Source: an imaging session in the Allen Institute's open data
# A visual cortex that goes quiet while the mouse drinks

The mouse in this session worked at a run. When it noticed that the picture on the screen had changed, it braked, licked, drank for about two and a half seconds and set off again. The picture kept flashing throughout and the eye stayed open. Yet in the middle of each drink, the cortical cells tuned to that picture gave only a tenth to a fifth of their usual response. When the mouse ignored a change and ran on, the same cells kept answering.

Much of what looks like adaptation to a repeated image was therefore, in this animal, tied to its own behaviour. True sensitivity to repetition was also present. It was clearest in the higher visual areas, and in two of them it was concentrated in the deeper cells.

## The circuit and the experiment

Primary visual cortex (V1) feeds a ring of higher areas, among them the lateromedial (LM), anterolateral (AL) and anteromedial (AM) areas. Excitatory neurons in all four were imaged together, about 11 times a second, using the calcium indicator GCaMP6f. Each area was sampled with one field at each of two depths, about 175 and 275 µm. There were 651 cells: 205 in V1, 194 in LM, 203 in AL and 49 in AM.

The mouse, a 130-day-old male, was held by the head on a running disc. It watched one of eight natural images flash for 0.25 s every 0.75 s. Licking within 0.75 s of a change of image earned water, and licking too early postponed the change. It knew the images from 12 earlier sessions, but this was the first day on which flashes were occasionally left out. The hour-long task lay between two five-minute periods of grey screen, and a short repeated film closed the session. The mouse caught 177 of 265 changes and licked on 5 of 38 sham changes. It ran for 80% of the task, and its median speed was 25 cm/s.

In all, 369 cells (57%) preferred a particular image, against 1% expected by chance. Of these, 221 peaked within 0.3 s of the start of the flash; I call them onset cells. A "usual" response is the response to a well-repeated image while the mouse runs without licking. Activity is measured by calcium events, the distinct transients that probably mark bursts of spikes. Events miss weak firing and exaggerate differences, so I also give a threshold-free estimate of firing where it matters.

## Responses collapse during the drink

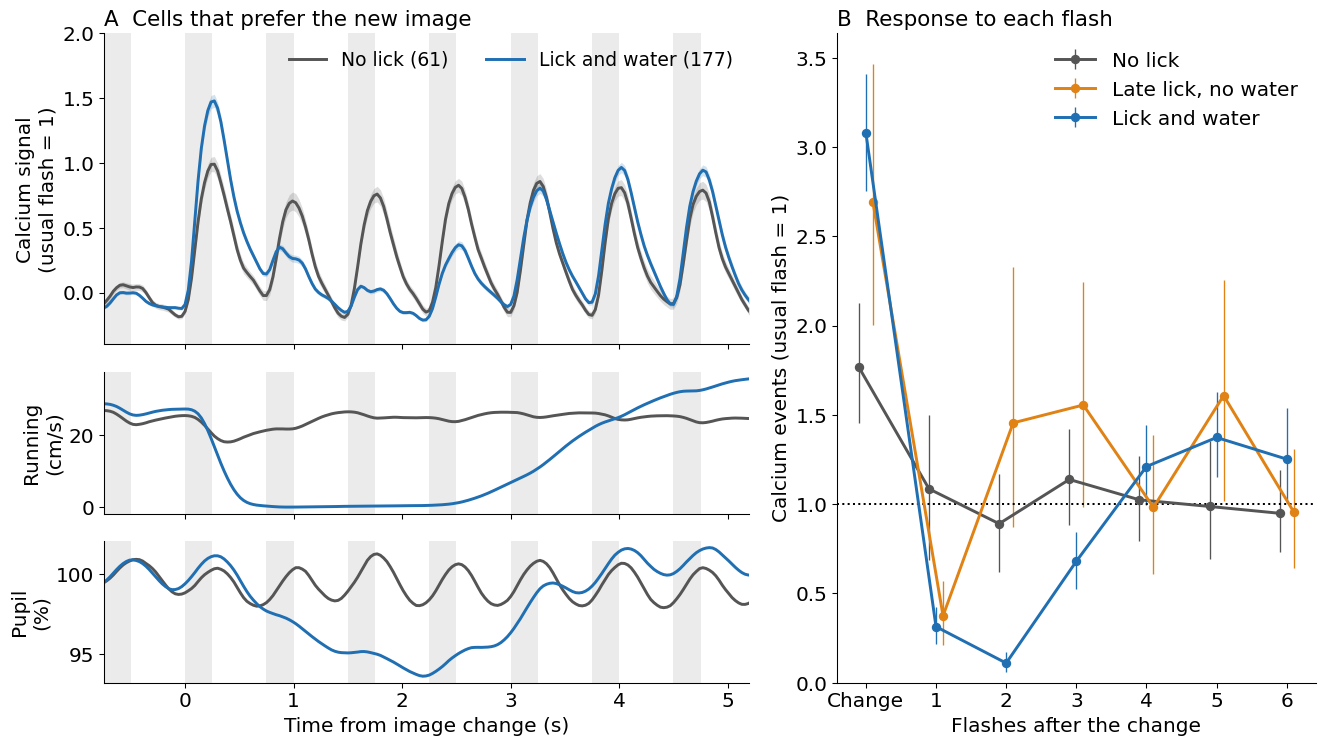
After a rewarded change, onset cells answered the next flash at 31% of their usual strength. The flash after that, 1.5 s from the change, drew only 11% (95% interval 6–17%; threshold-free estimates gave 14–22%). The third drew 68%, and by the fourth, as the mouse started running again, the response was back. In the figure, grey bands mark flashes. After the 61 changes that drew no lick, the first two repeats evoked 109% and 89% of the usual response. The stimulus sequence was the same, so repetition cannot explain the collapse.

The quiet was widespread. Across all cells, activity in mid-drink was about a third of usual. It fell significantly in 132 cells and rose in only 5, no more than chance would give. The flash response of the neuropil, the mesh of axons and dendrites between the cell bodies, fell to less than half of usual in all eight imaged fields. The population also lost information. It identified the image on 95% of ordinary flashes but on only 50% during the drink, where guessing would give 12.5%.

The cells were not simply tired, because those that had produced no event at the change were suppressed too, to 12%. Responses stayed at 15% on drinks with gaze in its usual position, and at 11% on those with the least sideways brain movement; movement in depth could not be measured. Standing still seems insufficient as well. During the film, rest lowered event rates by only 23%. The 15 task flashes that found the mouse still but not licking showed no collapse.

Water was not needed to start the suppression. On 27 changes the mouse stopped and licked just too late for a reward. The next response fell to 37%, then recovered one flash later as the mouse ran on. Mistaken stops to lick at an unchanged image roughly halved the next response if the mouse was still licking when it came, while briefer licks had much less effect. The suppression thus follows the act of stopping to lick, and lasts about as long.

Electrical recordings from other mice in this task also show mainly suppression around reward (Souza et al., 2026, Frontiers in Behavioral Neuroscience). Pupil size is known to track the cholinergic and noradrenergic input to cortex (Reimer et al., 2016, Nature Communications), and here the pupil narrowed by 5% during the drink. My guess is that switching from seeking to consuming briefly withdraws that drive, or recruits inhibition. A narrow pupil at other times did not weaken responses, however, so arousal as read from the pupil is not the whole explanation.

## Deeper cells in LM and AL signal change

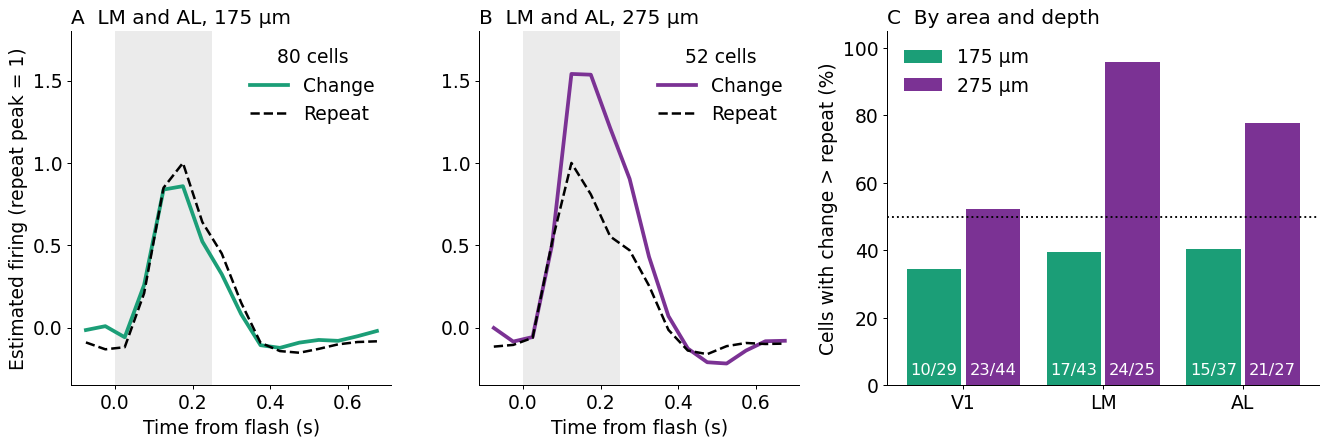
A change of image can only be detected by comparison with what came before. In LM and AL, the cells that showed this comparison most clearly lay at 275 µm. There, 45 of 52 onset cells (87%) fired more when their image had just appeared than when it was repeated. Just 100 µm above, only 32 of 80 (40%) did so. Threshold-free, the deeper cells responded 1.7 times as strongly to a change as to a repeat (interval 1.4–2.2). The upper cells responded 0.9 times as strongly (0.6–1.2). Calcium events gave larger ratios in the same order, 4.9 and 1.6. The contrast held in both areas when cells were chosen on one half of the trials and measured on the other.

V1 was ambiguous. Its deeper cells favoured changes when judged by events (2.9 against 1.3 above), but both depths gave 1.1 threshold-free. AM had too few cells to compare depths, but it signalled change strongly. Nearly nine in ten of its onset cells, most of them deep, favoured changes, with a threshold-free ratio of 2.0.

The extra firing in deep LM and AL mainly followed the stimulus and not the decision. Its threshold-free ratio was 1.7 on rewarded changes and 1.6 on ignored ones, but 1.0 when the mouse mistakenly licked at a repeat. It was largest for each cell's preferred image, though the second-best image gained at least as much in proportion. It was present within 0.2 s of the flash, well before licking.

A likely mechanism is short-term depression of the synapses that carry each image: one presentation weakens them, while those carrying other images stay fresh. Networks built this way reproduce mouse behaviour in this task (Hu et al., 2021, PLoS Computational Biology). As recovering synapses would predict, the deeper cells responded about 1.2 times as strongly after the pause of a missing flash, and the upper cells did not. This session suggests that the effect is unevenly distributed, with upper cells reporting which image is present and deeper cells adding whether it has just changed. The two depths may hold different cell classes. Deeper cell outlines in LM and AL were about a third larger than upper ones (175–182 against 129–135 µm²), whereas V1 showed no such difference. They might belong to upper layer 5, but no anatomy confirms this.

## The cortex and the legs kept detecting when the tongue faltered

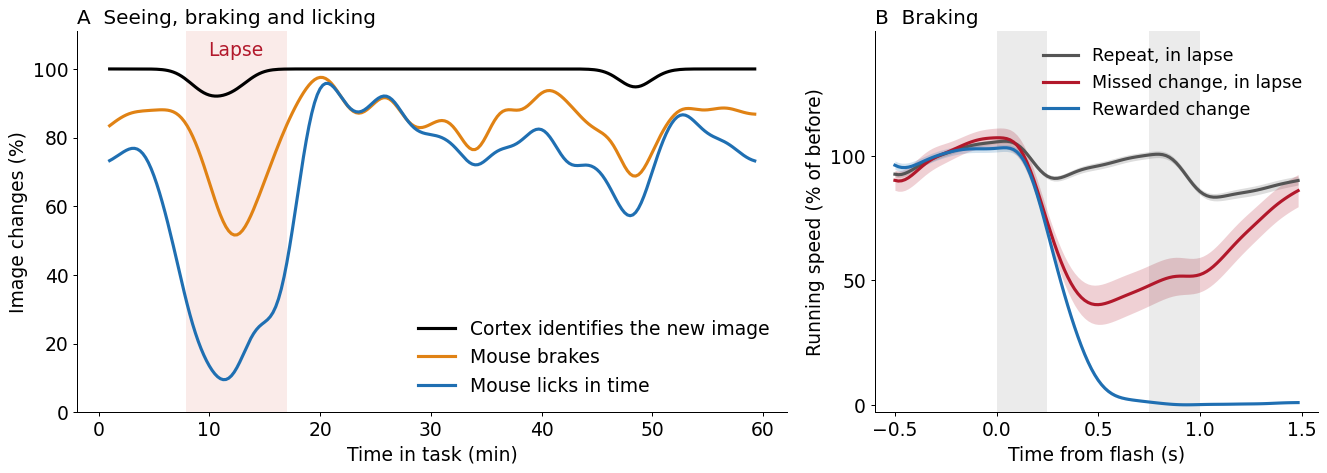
Braking was the mouse's first sign of detection. It began about 0.17 s after a change and had halved the running speed by 0.3 s. The first lick came at a median of 0.51 s.

From about minute 8 to minute 17, the mouse appeared to give up. It caught 6 of 46 changes (13%), against 78% during the rest of the hour. Yet it still braked to less than half speed for 64% of changes, down from 85% at other times but far above the 5% for repeats. Of 39 missed changes that it met at a run, 23 drew a brake, and 11 of those ended in a late lick.

Visual cortex carried on almost unaltered. Onset cells gave 91% of their usual response, and the population identified the new image on 44 of the 46 changes. The change signal survived too: deep LM and AL cells responded 1.65 times as strongly to changes as to repeats, against 1.8 outside the lapse. The lapse probably arose downstream, in the step from noticing to licking in time.

Cortical responses were not wholly unrelated to success. Over the full hour, onset cells as a whole responded less to changes that drew no lick than to rewarded changes to the same image: 62% as much by events and 84% threshold-free. But the image that the mouse caught least often, 11 times in 34, was identified by the population every time it appeared as a change.

Braking had its own small set of cells. At least 22 fired when the mouse braked at an unchanged image, about three times the number expected by chance. They were commoner in AM (7 of 49) than elsewhere (15 of 602). After real changes, they reached about 3.5 times their average activity whether or not a lick followed the brake, and 0.8 times if the mouse ran on. Braking jolted the brain sideways by 3–4 µm, but the cells also fired on brakes with little jolt. They may receive a motor signal, or respond to the small eye movement that accompanies stopping.

## A third of the image cells fire after the image has gone

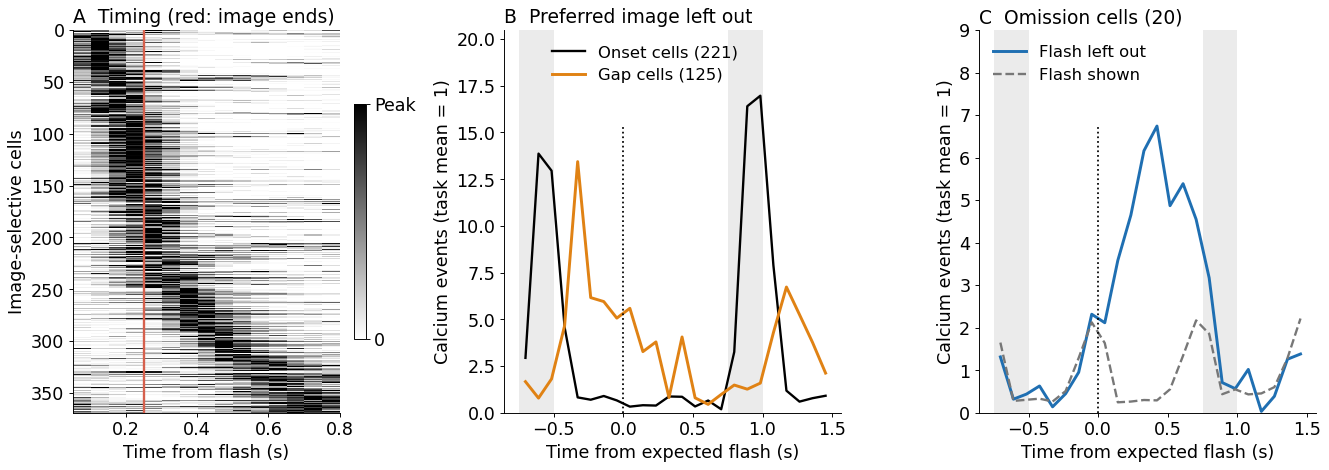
The grey gap between flashes was not empty. Of the 369 selective cells, 125 (34%) peaked more than 0.1 s after their image disappeared, and 80 peaked more than 0.2 s after. These gap cells made up about a third of selective cells in every area. Each selective cell kept its own moment: in 92%, peak times from two separate halves of the trials agreed within 0.1 s, against 46% by chance. Panel A shows one half of the trials, with cells ordered by the other half.

In the last 0.3 s before the next flash, the population's calcium events still identified the vanished image 64% of the time. Gap cells alone reached 59% and onset cells alone 30%. The information therefore passes to different cells, and is not just the slow decay of calcium in the cells that fired first.

This trace behaved like an echo and not a forecast. Gap cells already gave about 70% of their usual response after the first presentation of their image. When a flash was left out, onset cells did not fill in the expected picture, and gap-cell activity dwindled to a quarter of its normal level (panel B). Identification of the image from events fell to 14%, essentially chance, a little over a second after the last image ended. Some trace remained in the fluorescence itself, but lingering calcium could account for that.

Offset responses and rebound from image-specific inhibition could produce such a sequence. It bridges the normal half-second gap but largely fades over the 1.25 s left by an omission, and the mouse's errors fit that limit. It braked for only 1 of 79 omissions that it met at a run, but for 48% of the unchanged images that followed an omission, against 8% of ordinary repeats. Mice are known to make this error, and recovery from synaptic depression also predicts it (Hu et al., 2021). This session cannot say which memory the animal used.

## A few cells outside V1 fire when a flash is missing

Twenty cells (3%) responded to omissions on this first day of meeting them, reaching about five times their average activity (panel C above). Twelve were in AL, seven in LM and one in AM. None of the 205 V1 cells qualified. A study of V1 and LM across many mice likewise found excitatory omission responses only in LM (Najafi et al., 2025, iScience). Here AL had at least as many such cells.

They look more like cells released from suppression than like detectors of surprise. Seventeen of the 20 were already ramping up at the end of ordinary gaps, until the next image cut them off. An omission let the ramp continue. When the task ended and the screen stayed grey, the typical cell remained at about twice its task average over the next minute, and two stayed far higher. Grey alone did not reproduce the full response, however. The typical cell was 2.9 times as active in an omission as during running across the long grey periods, so recent flashes probably contribute.

Their omission response grew by about three quarters from the first to the last third of the task. That could be learning on the first day of omissions. However, their ordinary ramps grew by more than half as well, while the pupil widened and the mouse ran faster, so a change of state could also explain it. The growth was not shared by the whole cortex, since onset cells responded no more strongly at the end than at the start.

Inhibitory VIP neurons show similar ramps with familiar images (Garrett et al., 2020, eLife). Ramps also occur in untrained mice, where they reflect recovery from the last stimulus (Huang et al., 2026, Science Advances). These excitatory cells may share the VIP cells' input, or be disinhibited by them.

## The image code is sparse, intermingled and mostly stable

On an average flash, only 2.4% of cells produced a detectable event. The median selective cell did so on 7.5% of the flashes of its favourite image. That image nevertheless accounted for 48% of its activity, and the runner-up for 12%.

Neighbours had little shared taste. Cells 20–50 µm apart preferred the same image in 12% of pairs, and cells more than 200 µm apart in 14%. Pairs spanning the two depths gave 13%, and chance is about one in eight. Only pairs closer than 20 µm were more alike (19%), probably because their light mixes. Shared preference mattered a little for trial-to-trial fluctuations. Within a field, the correlation was about 0.01 for cells with the same favourite and a third of that for others. This is what one would expect of weakly coupled groups defined by their inputs and scattered through the tissue.

Of 209 cells that were selective in the first 20 minutes, 75% had the same favourite in the last 20. Comparable samples interleaved in time agreed for 89%, so some change exceeded measurement noise. It had no overall direction: 18 selective cells grew steadily stronger and 23 weaker. The tissue also slid 11–26 µm sideways over the hour, so a slow shift of focus could account for part of this drift.

## A film wakes cells that the task leaves idle

The median cell's event rate rose from 1.2 per minute in the task to 3.3 in the film, and 73% of cells became more active. On the grey screen it was 0.8 both before and after the task, so the rise was not simply a matter of time. In V1, LM and AL the upper cells gained most. The typical upper cell's activity rose 3.6- to 5.1-fold, against 1.4- to 2.5-fold for deeper cells. That was because the upper cells had been quieter in the task; in the film, both depths reached 3.1–3.6 events per minute. A third of all cells followed the film reliably across repeats. That share was nearly the same among cells with a favourite task image (34%) and those without (31%).

Many cells that seemed unresponsive in the task were thus working visual neurons that eight still pictures did not suit. Motion and variety probably explain much of the difference. Long familiarity with the task images may contribute, but one session in one mouse cannot separate these causes.

